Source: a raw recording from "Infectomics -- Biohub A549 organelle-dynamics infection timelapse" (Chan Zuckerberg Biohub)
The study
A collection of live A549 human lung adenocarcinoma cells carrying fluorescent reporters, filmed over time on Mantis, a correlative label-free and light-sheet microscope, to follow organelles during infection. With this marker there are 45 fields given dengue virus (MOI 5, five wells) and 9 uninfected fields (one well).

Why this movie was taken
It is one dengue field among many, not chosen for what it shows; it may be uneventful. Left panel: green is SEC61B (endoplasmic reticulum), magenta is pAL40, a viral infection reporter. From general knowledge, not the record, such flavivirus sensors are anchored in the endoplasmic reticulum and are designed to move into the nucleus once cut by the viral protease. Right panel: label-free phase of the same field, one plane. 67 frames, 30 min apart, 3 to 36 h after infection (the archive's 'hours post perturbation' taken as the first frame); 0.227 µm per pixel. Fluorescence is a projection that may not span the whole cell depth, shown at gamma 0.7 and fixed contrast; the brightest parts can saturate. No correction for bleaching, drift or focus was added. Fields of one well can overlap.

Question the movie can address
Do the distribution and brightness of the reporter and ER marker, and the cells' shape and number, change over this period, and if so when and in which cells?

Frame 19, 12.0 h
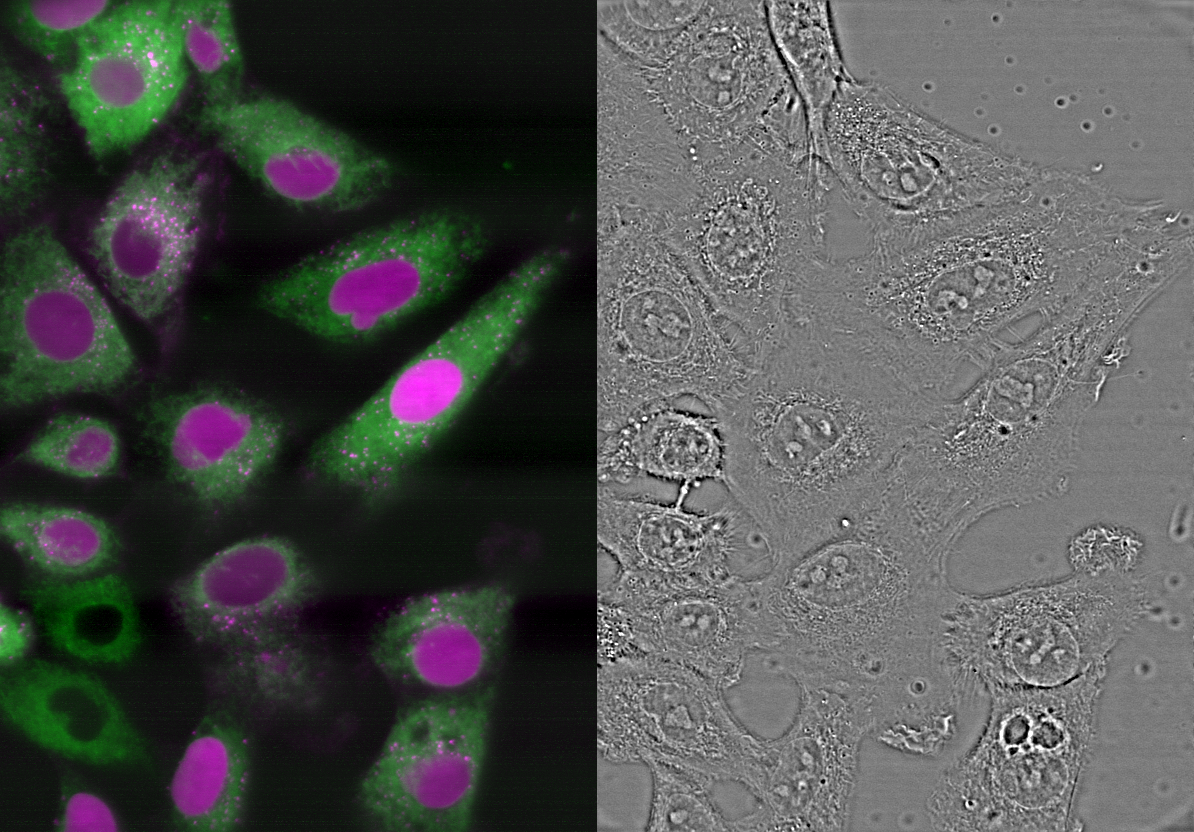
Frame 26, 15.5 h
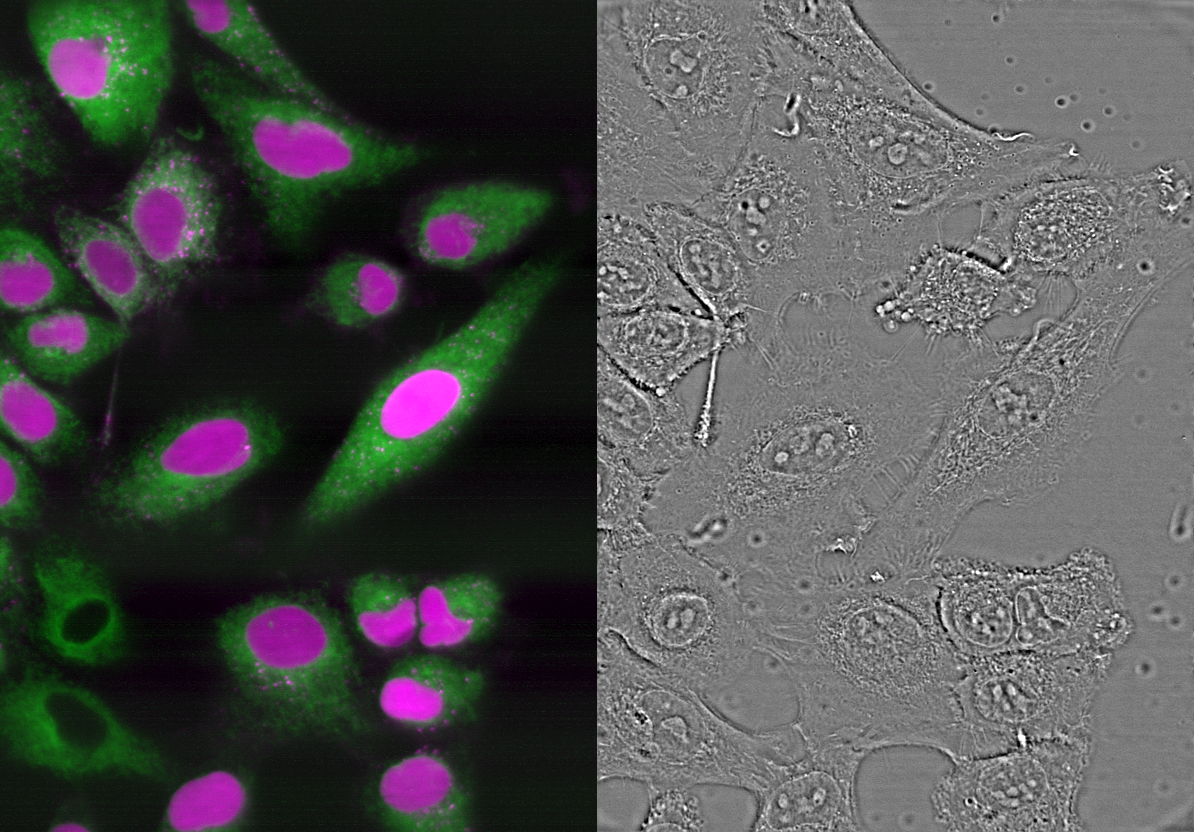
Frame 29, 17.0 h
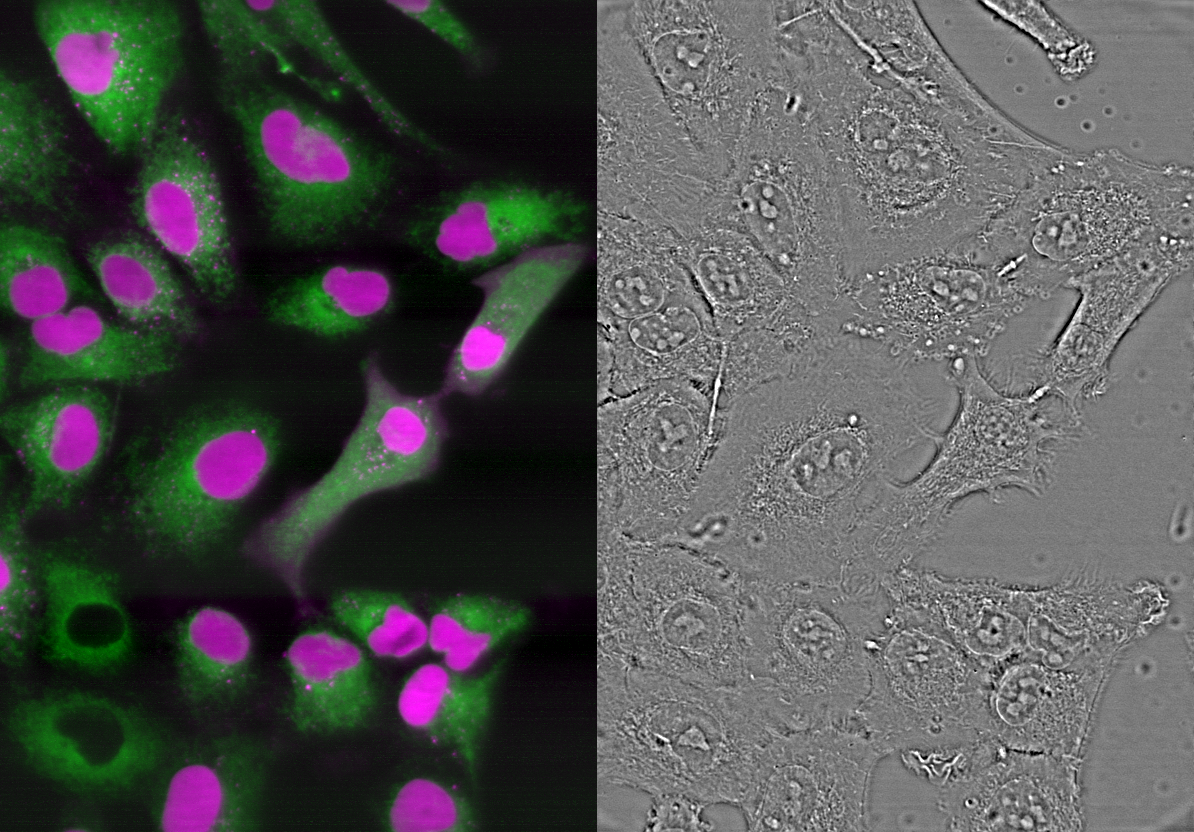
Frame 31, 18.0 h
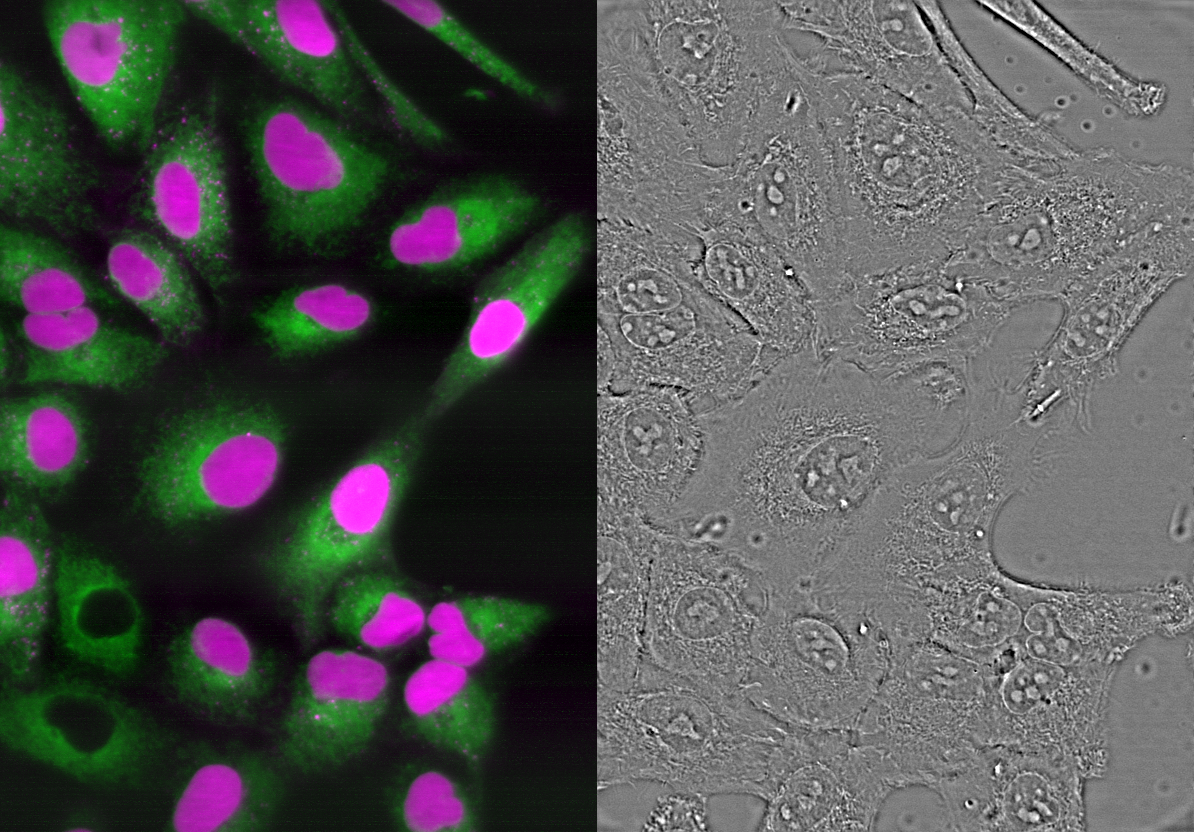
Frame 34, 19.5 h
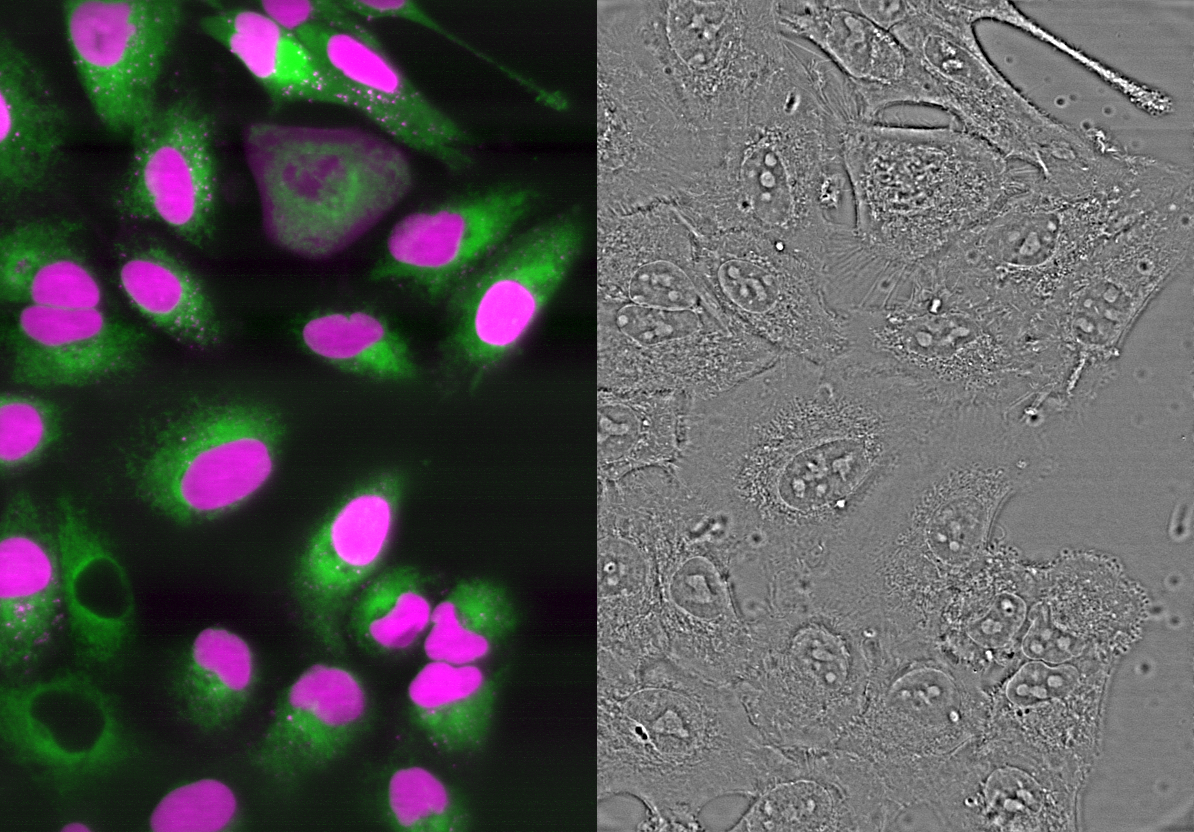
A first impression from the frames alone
Reporter-positive cells complete one division after the reporter enters the nucleus, but their followed daughters do not divide again. Frames: divisions of reporter-positive cells crowd between about 10.5 and 21 h. The daughters that can be followed then stay in interphase to 36 h, about 22-23 h for the pairs born near 13-14 h and about 19 h for the leader's lower daughter. The central lineage earlier cycled in roughly 17 h and one reporter-poor sister in about 21 h. The two late reporter-positive divisions (26-27.5 h) involve an upper-left cell not seen to divide earlier and an edge cell of unknown history. Inference: infection could spare the mitosis already under way yet lengthen the next cycle, which the notes' statement that infection does not block division would miss. Crowding, light dose or ordinary variation (the other reporter-poor sister took about 29 h) could explain it too.

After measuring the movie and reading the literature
Early dengue signal may stop daughters dividing again
In four filmed dengue fields, daughters of human lung cells divided a second time less often than uninfected daughters (6 of 44 tracked, one of the six only seen rounding up), and none of the 15 long-followed daughters with a stronger infection signal soon after birth did so, though whether infection itself is the cause is untested.

The main dengue movie does not settle the question by itself. None of its 13 followed daughters, born 13-17 h, divided by 36 h, so the first reader saw correctly. But in two uninfected fields daughters took 18-27.5 h to divide again, and 59% were still undivided after 22.5 h. A wait of 19-23 h is ordinary (p=0.14). In the same movie two central sisters, born about 3.5 h, divided again at 19.5 and 20.5 h with reporter in the nucleus.

Daughters born earlier in other wells give the longer test. In A3, 0 of 11 divided, seven of them over 25.5-30.5 h; one other died. In B2, 1 of 10 divided. In B3, opened last, 2 of 8 divided and a third rounded without clear completion. So the blanket rule is wrong, yet second divisions are scarce: 6 of 44 in four dengue fields, log-rank expectation 14.4, p=0.003. Of daughters of known fate, 6 of 22 divided, against 15 of 17 uninfected.

Reporter level soon after birth sorts the exceptions. Sampled once at about 2.5-3.5 h of age, 6 of 7 dim daughters went on to mitosis and 0 of 15 brighter ones followed 24 h or more did. Among those born by 7.5 h the split is 6 of 7 against 0 of 7. This cut-off was found after the fact, the gap is narrow (0.145 against 0.159), the families are few, and one dim B2 daughter stayed undivided for 29.5 h.

The likeliest reading, which is inference, is that infection well under way early in a daughter's life delays or blocks its next division, while infection that rises later does not stop a cycle already running. Cause, mechanism and the waiting stage are untested. Daughter nuclei mostly ended smaller than pre-mitotic mothers, only a hint, and one matched its mother.

Against a viral cause: the controls come from one well, tracing was unblinded, and a reporter-poor A3 pair was undivided at 23.5 h. Crowding is unlikely, as the control fields were fuller yet divided more. Projection and saturation could distort brightness and area, but not remove divisions from one condition only.

No paper accompanies the data. The nearest paper opened, PMC9640912 (passages), films a similar dengue reporter and reports no divisions there. Arrest by other viruses is well known. What remains new is the lineage count and its link to early reporter level. Next: blinded tracking of all 45 dengue and 9 control fields with this cut-off fixed beforehand, then a cell-cycle reporter.

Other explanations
1. Too short a follow-up with ordinary slow cycles. For: uninfected cycles run 18-27.5 h, and eight control daughters born 13-18 h did not divide either; this alone can explain the MAIN movie (p=0.14). Against as a full account: 16 of 22 dengue daughters of known fate undivided at 24-30.5 h, against 2 of 17 uninfected. About 0.15.
2. Well effect, light dose, or expression/reporter load. For: only one uninfected well; a reporter-poor A3 pair born 12.5 h was undivided at 23.5 h; SEC61B-bright control daughters were slow. Against: same filming schedule, and at least one reporter-poor main-movie sister divided again (25 h). About 0.15.
3. Missed mitoses or tracking error. Unblinded eye tracing in crowded fields; automated linking failed in touching nuclei. Against: the same method found divisions in controls and B3. About 0.07.
4. Crowding. Control fields end more crowded yet divide more. About 0.03.
5. Interferon or stress response rather than a direct viral block: a form of the infection explanation, not separable here.

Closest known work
Nearest opened: PMC9640912 (passages only), a dual ER/flavivirus-protease reporter filmed in dengue-infected U2OS cells for about 20-24 h. Same reporter logic and ER marker; the passages returned report translocation timing, no divisions or lineages. Left as new: second-division counts by lineage and their relation to reporter level soon after birth.
PMC8874441 (opened, passages only): vaccinia causes a general cell cycle arrest; different virus.
Not opened, abstracts only: PMC5180086 (Zika reduces proliferation and causes abnormal mitoses in neural progenitors); PMC5303270 (Zika centrosome and spindle defects, states Zika can impair cell cycle progression); PMC3360651 (RSV matrix protein, G1 arrest in A549).
From memory, untested: a report that S phase enhances DENV2 replication in mosquito but not human cells. The searches cover open papers by title and abstract only.

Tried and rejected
Blanket claim that reporter-positive daughters do not divide again: rejected by B3 and the central sisters. Claim that the main movie alone shows it: rejected, p=0.14 (0.34 with central sisters). A smaller p (0.0002) left out early births and B3; replaced by p=0.003 with all. Automated linking as sole evidence: merged or lost touching nuclei; one script stopped on a short track. Nuclear size as proof of a G1 wait: not enough, one daughter reached its mother's size.
Earlier wording corrected: the reporter was sampled about 2.5-3.5 h after birth, not up to 6 h, and 14.4 is a pooled log-rank expectation, not a control-only rate.
Processing: a projection, gamma 0.7 and saturation can distort reporter level and nuclear area, but cannot remove divisions from dengue fields only, since uninfected movies share them. I read every frame of the followed period in five movies except parts of one control strip at 1 h steps; the phase panels were not scored.

